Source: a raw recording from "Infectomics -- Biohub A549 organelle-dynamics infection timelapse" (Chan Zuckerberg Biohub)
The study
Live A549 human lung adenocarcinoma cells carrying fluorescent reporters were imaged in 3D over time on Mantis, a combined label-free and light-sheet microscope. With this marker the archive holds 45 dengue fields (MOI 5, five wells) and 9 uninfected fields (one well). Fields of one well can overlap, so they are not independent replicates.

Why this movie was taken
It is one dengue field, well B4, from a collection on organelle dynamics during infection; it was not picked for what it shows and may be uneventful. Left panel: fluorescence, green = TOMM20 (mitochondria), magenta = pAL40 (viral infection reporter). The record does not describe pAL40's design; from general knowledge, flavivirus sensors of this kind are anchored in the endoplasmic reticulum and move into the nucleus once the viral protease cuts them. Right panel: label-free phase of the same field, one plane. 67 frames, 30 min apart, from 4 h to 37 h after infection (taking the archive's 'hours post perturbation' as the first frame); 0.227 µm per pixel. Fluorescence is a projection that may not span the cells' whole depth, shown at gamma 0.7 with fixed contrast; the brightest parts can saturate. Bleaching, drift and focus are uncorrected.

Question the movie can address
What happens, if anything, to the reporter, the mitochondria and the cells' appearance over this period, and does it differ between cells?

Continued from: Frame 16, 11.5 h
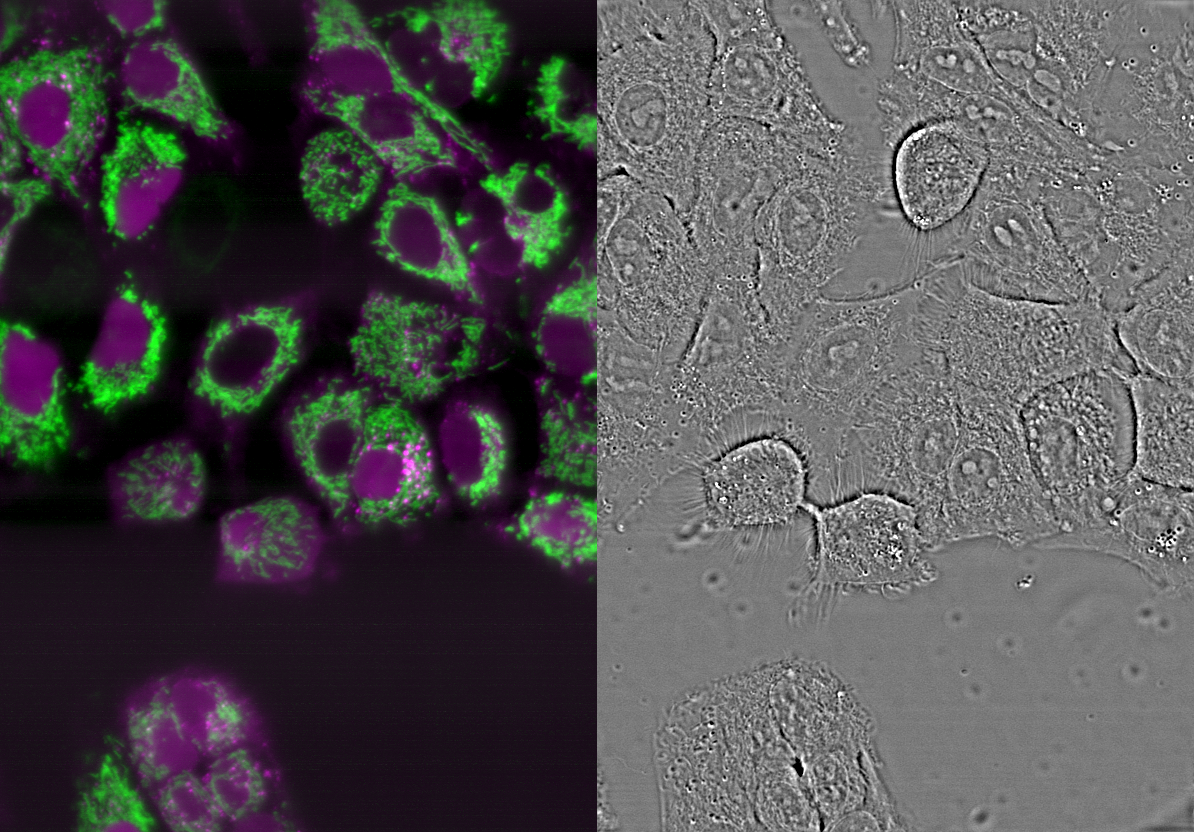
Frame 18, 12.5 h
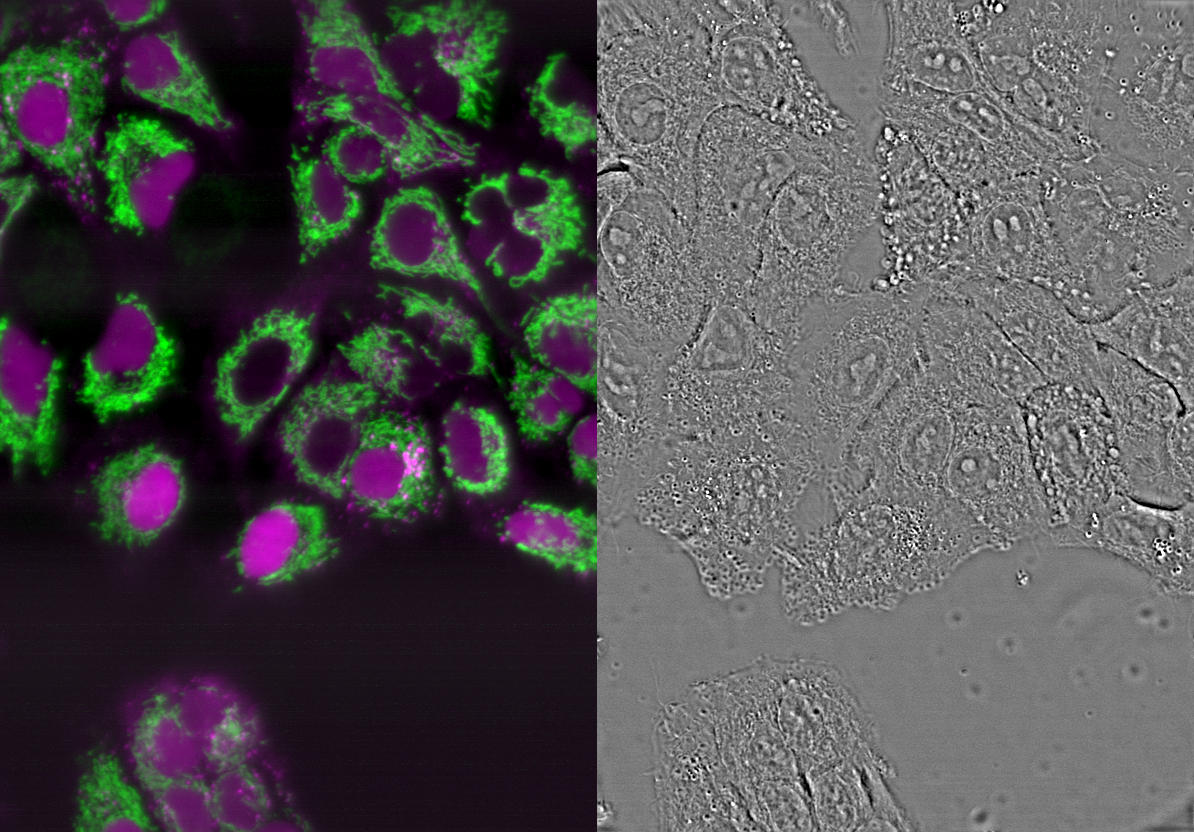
The lamella cell's two daughters have refilled their nuclei with pAL40, becoming the brightest in the field by 12 h and staying so at 12.5 h as they spread broad, granular margins. The dispersed reporter therefore remained able to enter nuclei once the envelopes reformed, as expected of a pool freed by viral protease. Smaller daughter nuclei may concentrate it, so brightness alone does not prove faster cleavage.

Three other divisions serve as an internal comparison. The rounded cell beside the gap, the lobed-nucleus cell and a cell at the right-hand edge each yield two compact daughters at 12 h, confirming the two suspected mitoses. By 12.5 h these daughters have flattened, the gap pair with blebbed margins, yet their nuclei stay dark to moderate in pAL40. Exit from mitosis alone thus does not explain the strong signal.

Mitochondria regroup as threads around the nuclei in infected-looking and dim daughters alike. The puncta-rich cell keeps its nuclear gain.

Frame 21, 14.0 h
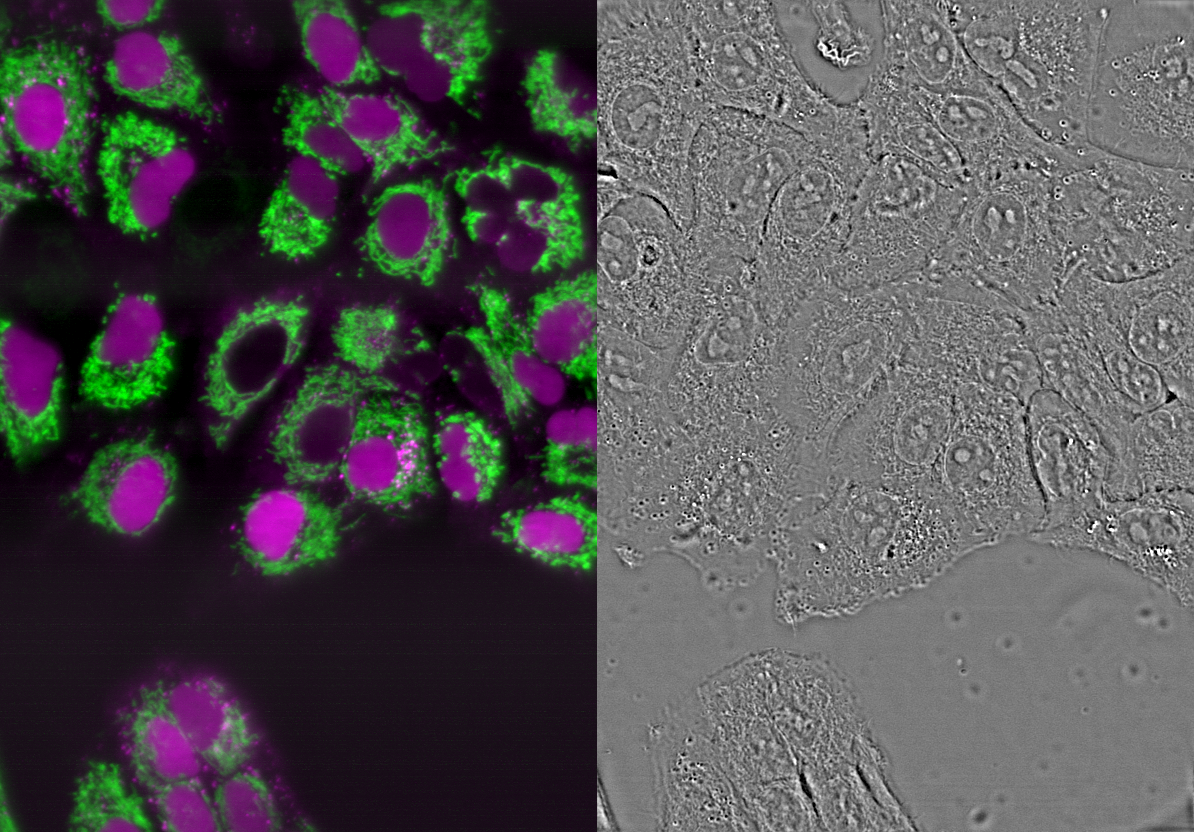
The reporter response now involves more of the population instead of standing out in a few cells. Several non-dividing cells in the upper right-hand island gain nuclear pAL40 gradually from 12.5 to 14 h, and the lower-island nuclei become distinct from their hazy cytoplasm. Of the two dark nuclei near the puncta-rich cell, the elongated one stays dark, arguing against field-wide brightening, while the adjoining one has begun a faint rise and is still about five times dimmer than the puncta-rich nucleus. This is probably viral protease reaching readable levels at different times, though delayed nuclear import after division may contribute in some cells.

The gap pair qualifies my earlier comparison: their nuclei have risen to moderate pAL40, still below the lamella daughters. The pair loses its blebs and spreads, closing most of the gap by 13.5 h as adhesions re-form; their mitochondria gather on opposite sides of adjacent nuclei.

Mitochondria stay threadlike in strongly and weakly responding cells. The elongated cell beside the puncta-rich one is an exception, with shorter, clumpier pieces by 14 h, but it is also narrowing, so geometry could explain this.

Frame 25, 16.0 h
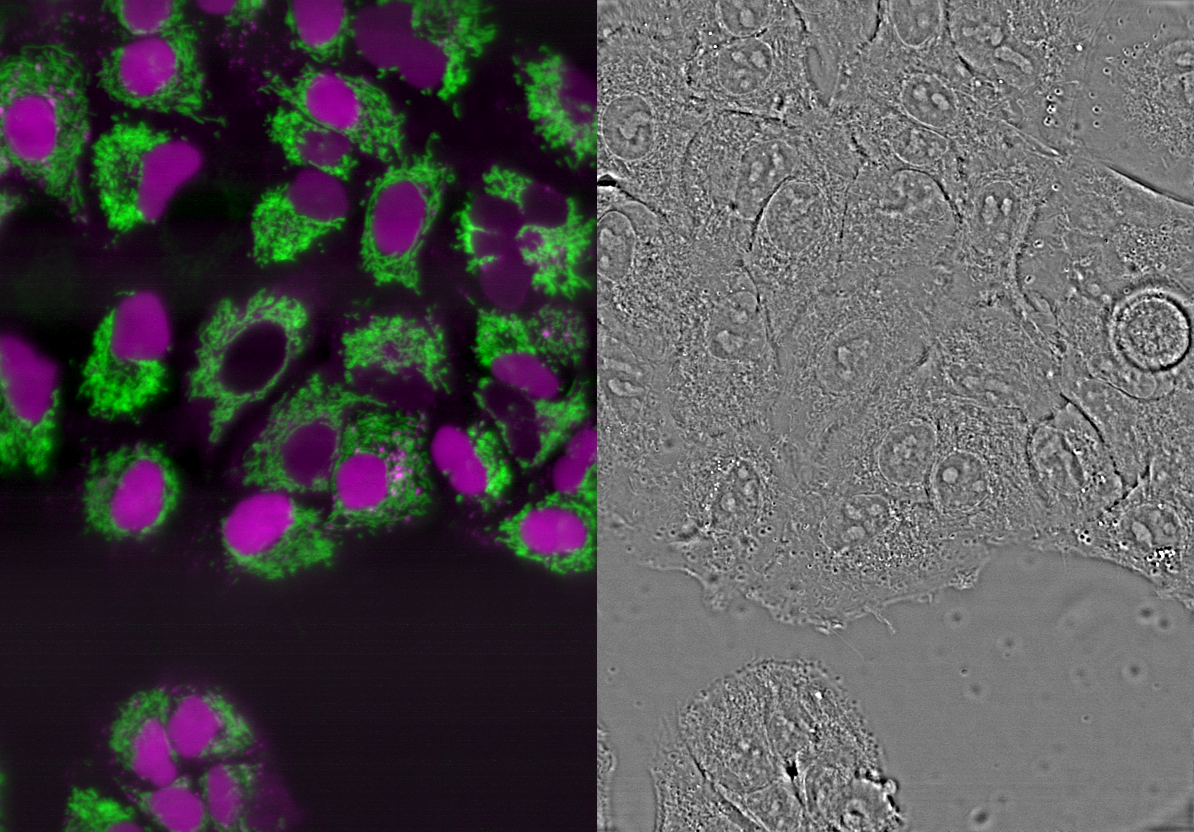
The reporter response keeps spreading: nuclear pAL40 rises gradually in several non-dividing cells of the upper island, while the lower-island nuclei stand out as their cytoplasmic haze falls, as expected if cleaved sensor is leaving the cytoplasm. One dark nucleus beside the puncta-rich cell shows only a slight gain, and the other stays dark.

A reporter-positive cell at the right-hand edge abruptly rounds between 15 and 15.5 h. Its distinct nuclear signal disappears and its mitochondria become short pieces, probably through mitotic entry and envelope breakdown as in the lamella cell. It remains round at 16 h without visible daughters.

The elongated cell beside the puncta-rich one re-spreads by 16 h, its pAL40-bright nucleus now a clear oval with mitochondria to one side, so contraction probably explains much of its earlier clumping. Elsewhere mitochondria remain threadlike, including around responding nuclei. At the lower island's margin, a cell appears to contract and bleb by 16 h, which could be division, detachment or stress.

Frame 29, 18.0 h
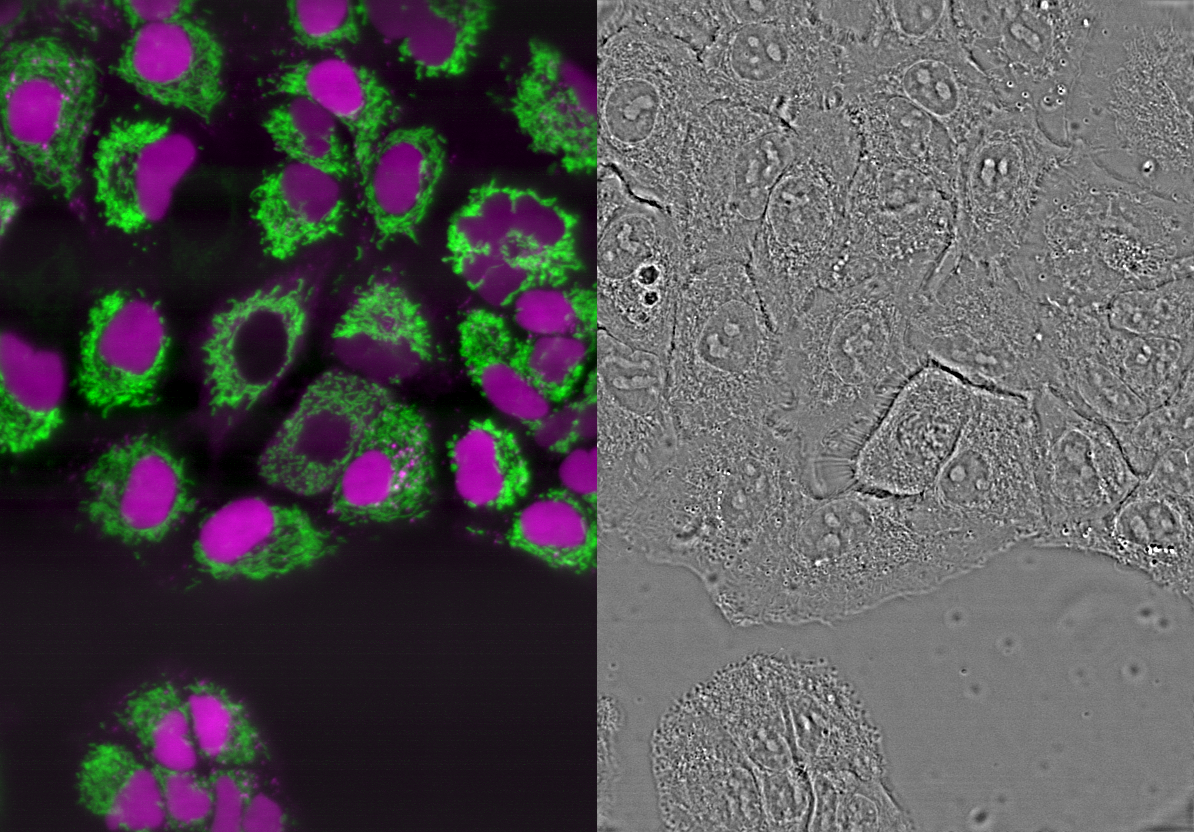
The reporter-positive cell at the right-hand edge completes its division: it cleaves between blebbing daughters at 16.5 h, then flattens. pAL40 returns to both daughter nuclei by 17.5 h, one brighter than the other, supporting mitotic dispersal rather than loss of the sensor.

The lower island shows the same cycle. The blebbing margin cell, whose reporter was a diffuse haze at 16 h, has a distinct pAL40-positive nucleus by 16.5 h, which fits exit from mitosis although a sister is not resolved. A second cell, at the island's left margin, rounds at 17 h; its reporter is dispersed at 17.5 h and back in a nucleus by 18 h, again probably after mitosis.

The puncta-rich cell's neighbour, which gained only modest nuclear pAL40, now probably enters mitosis too. Between 17.5 and 18 h it abruptly contracts, leaving a fan of retraction fibres, while its nuclear signal falls and its mitochondria become shorter and scattered. Contraction or stress could look similar, so daughters are needed to decide. The adjacent elongated nucleus remains dark after 14 hours of recording, suggesting an uninfected, delayed or weakly reporting cell. Established responders stay bright, and their mitochondria remain largely threadlike.

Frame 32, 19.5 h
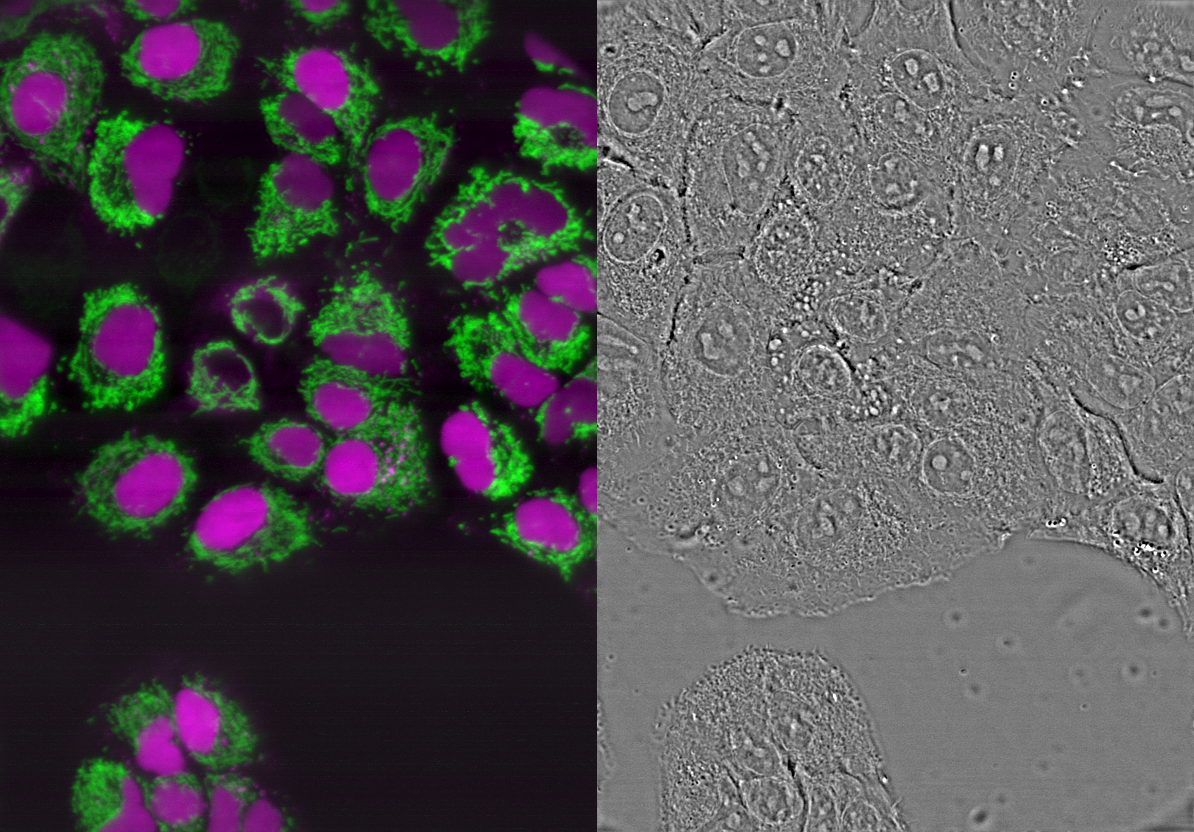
Four cells divide in this interval, and two neighbouring divisions give the clearest test yet of what the reporter means. The puncta-rich cell's neighbour was indeed in mitosis: it is round at 18.5 h and has two daughters by 19 h, with pAL40 already in their nuclei and brighter than in the mother before division. The cell with the persistently dark nucleus contracts at 18.5 h, cleaves between blebbing daughters at 19 h and re-forms two nuclei by 19.5 h, yet both exclude pAL40, which remains in the surrounding cytoplasm. Nuclear reassembly alone therefore does not load the sensor; uncleaved, ER-anchored reporter probably stays outside, although delayed infection remains possible.

A nearly TOMM20-negative cell and one at the upper right-hand edge also round at 18.5 h and appear to leave daughter pairs; the edge pair regains nuclear pAL40. Mitochondria, short and scattered in the first mother, regroup as threads in her daughters, as expected of reversible mitotic remodelling rather than lasting viral fragmentation.

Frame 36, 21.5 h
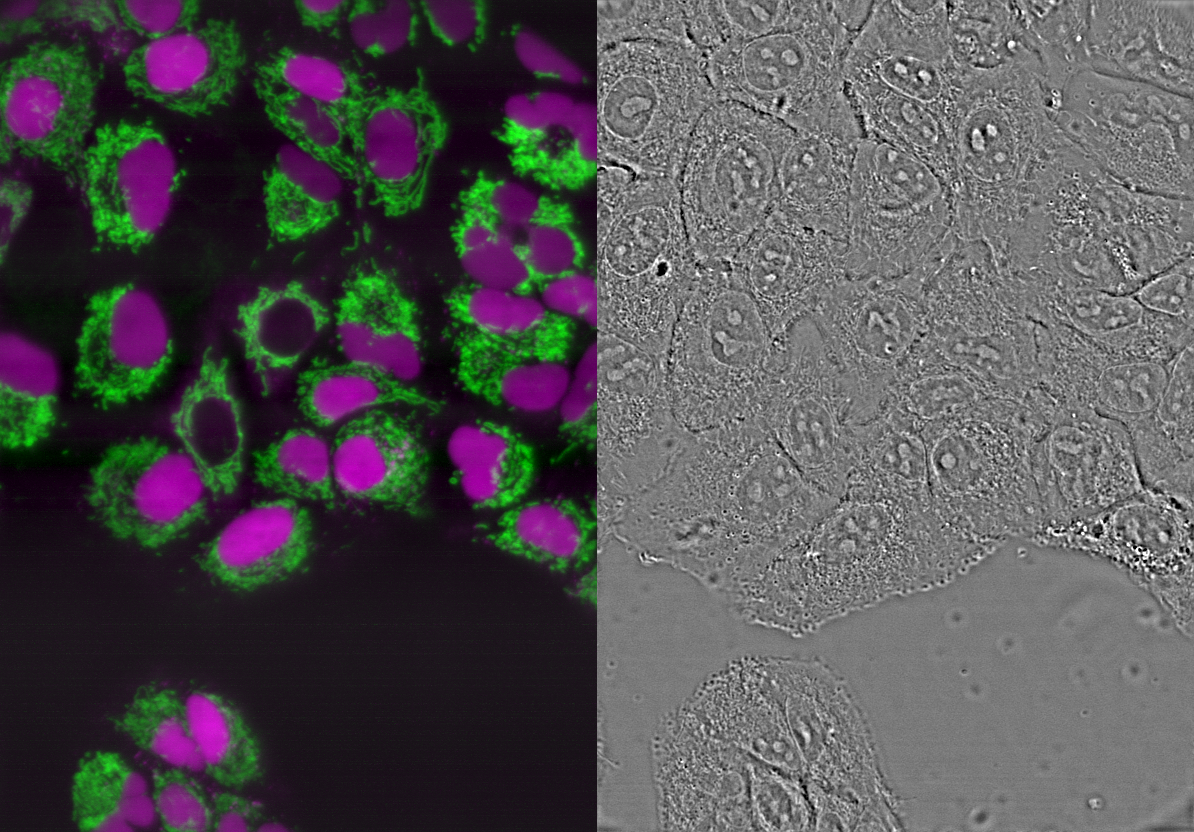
The two daughters of the dark-nucleus cell complete their return to interphase without taking up the reporter. Their blebs disappear by about 20.5 h as they re-adhere and spread, one becoming elongated. Their nuclei enlarge, and mitochondria settle around them as threaded cages. pAL40 remains outside both nuclei at 21.5 h, so slow import after mitosis is now less likely. Little or no sensor cleavage fits better, though this cannot distinguish an uninfected lineage from delayed infection.

A reporter-positive cell at the upper margin provides a contrast: it is round at 20 h with no distinct nuclear signal, then two neighbouring pAL40-positive nuclei are visible by 21 h, consistent with division and re-import.

In the upper right-hand island, a cell with a ring-like, multilobed nucleus gradually remodels it into more separate lobes, with mitochondria between them and no rounding. An earlier faulty division could explain this, but overlapping cells remain possible and no link to infection is shown. Mitochondria in established responders remain largely threadlike.

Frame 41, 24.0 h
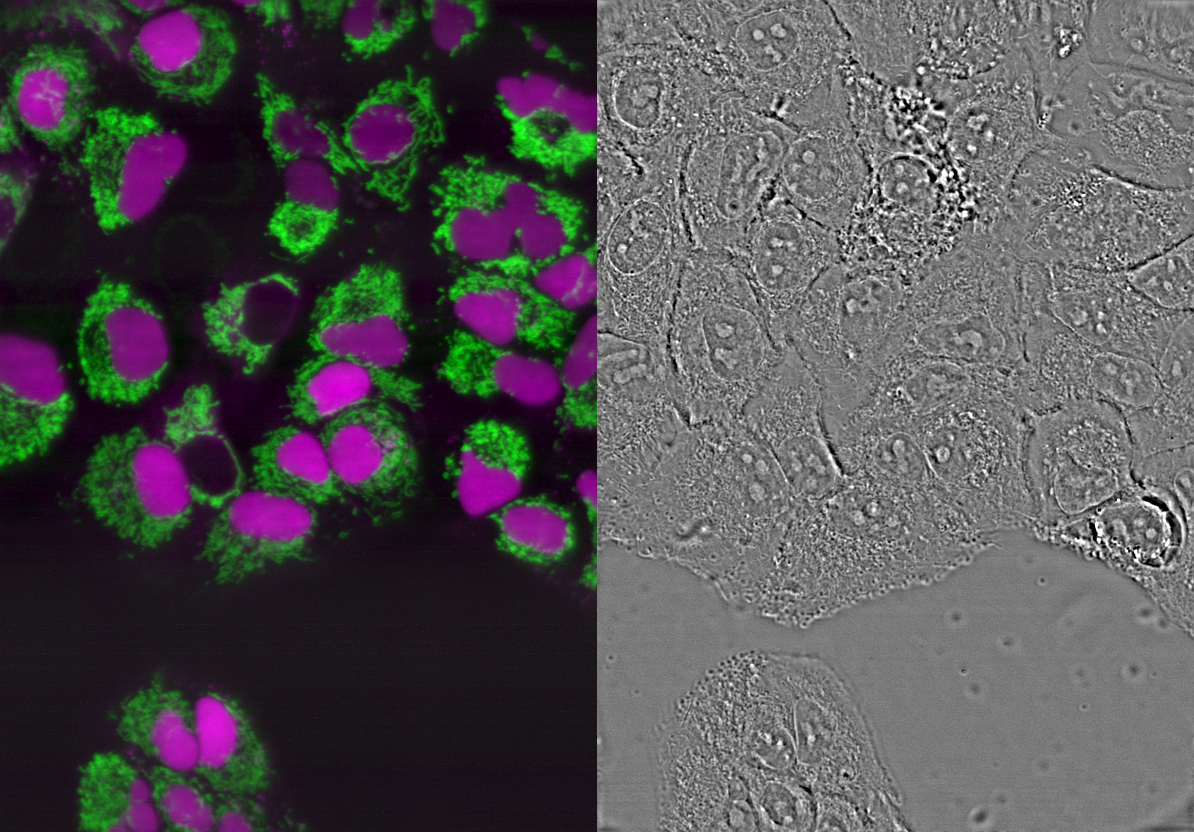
Cell death probably now enters the record. In the upper island, the reporter-positive cell above a dimmer-nucleus neighbour has a bright, intact nucleus until 23 h, but by 23.5 h its pAL40 and TOMM20 signals are gone and a mass of refractile blebs occupies its place, partly dispersed by 24 h. No daughters appear, so apoptosis or lysis fits better than division. Viral stress could be the cause, but other responders stay intact and one death cannot show it.

The cell just below becomes granular by 23 h, before this collapse, and its mitochondria draw into a compact cluster by 24 h. It may be stressed, though its nucleus persists. A reporter-positive cell at the free margin also contracts and becomes more refractile, without losing its nucleus.

The dark-nucleus daughters still exclude pAL40; their mitochondria shift to one side, probably with migration. The multilobed nucleus draws its lobes together again, so its earlier separation was reversible. Mitochondria elsewhere show no consistent change.

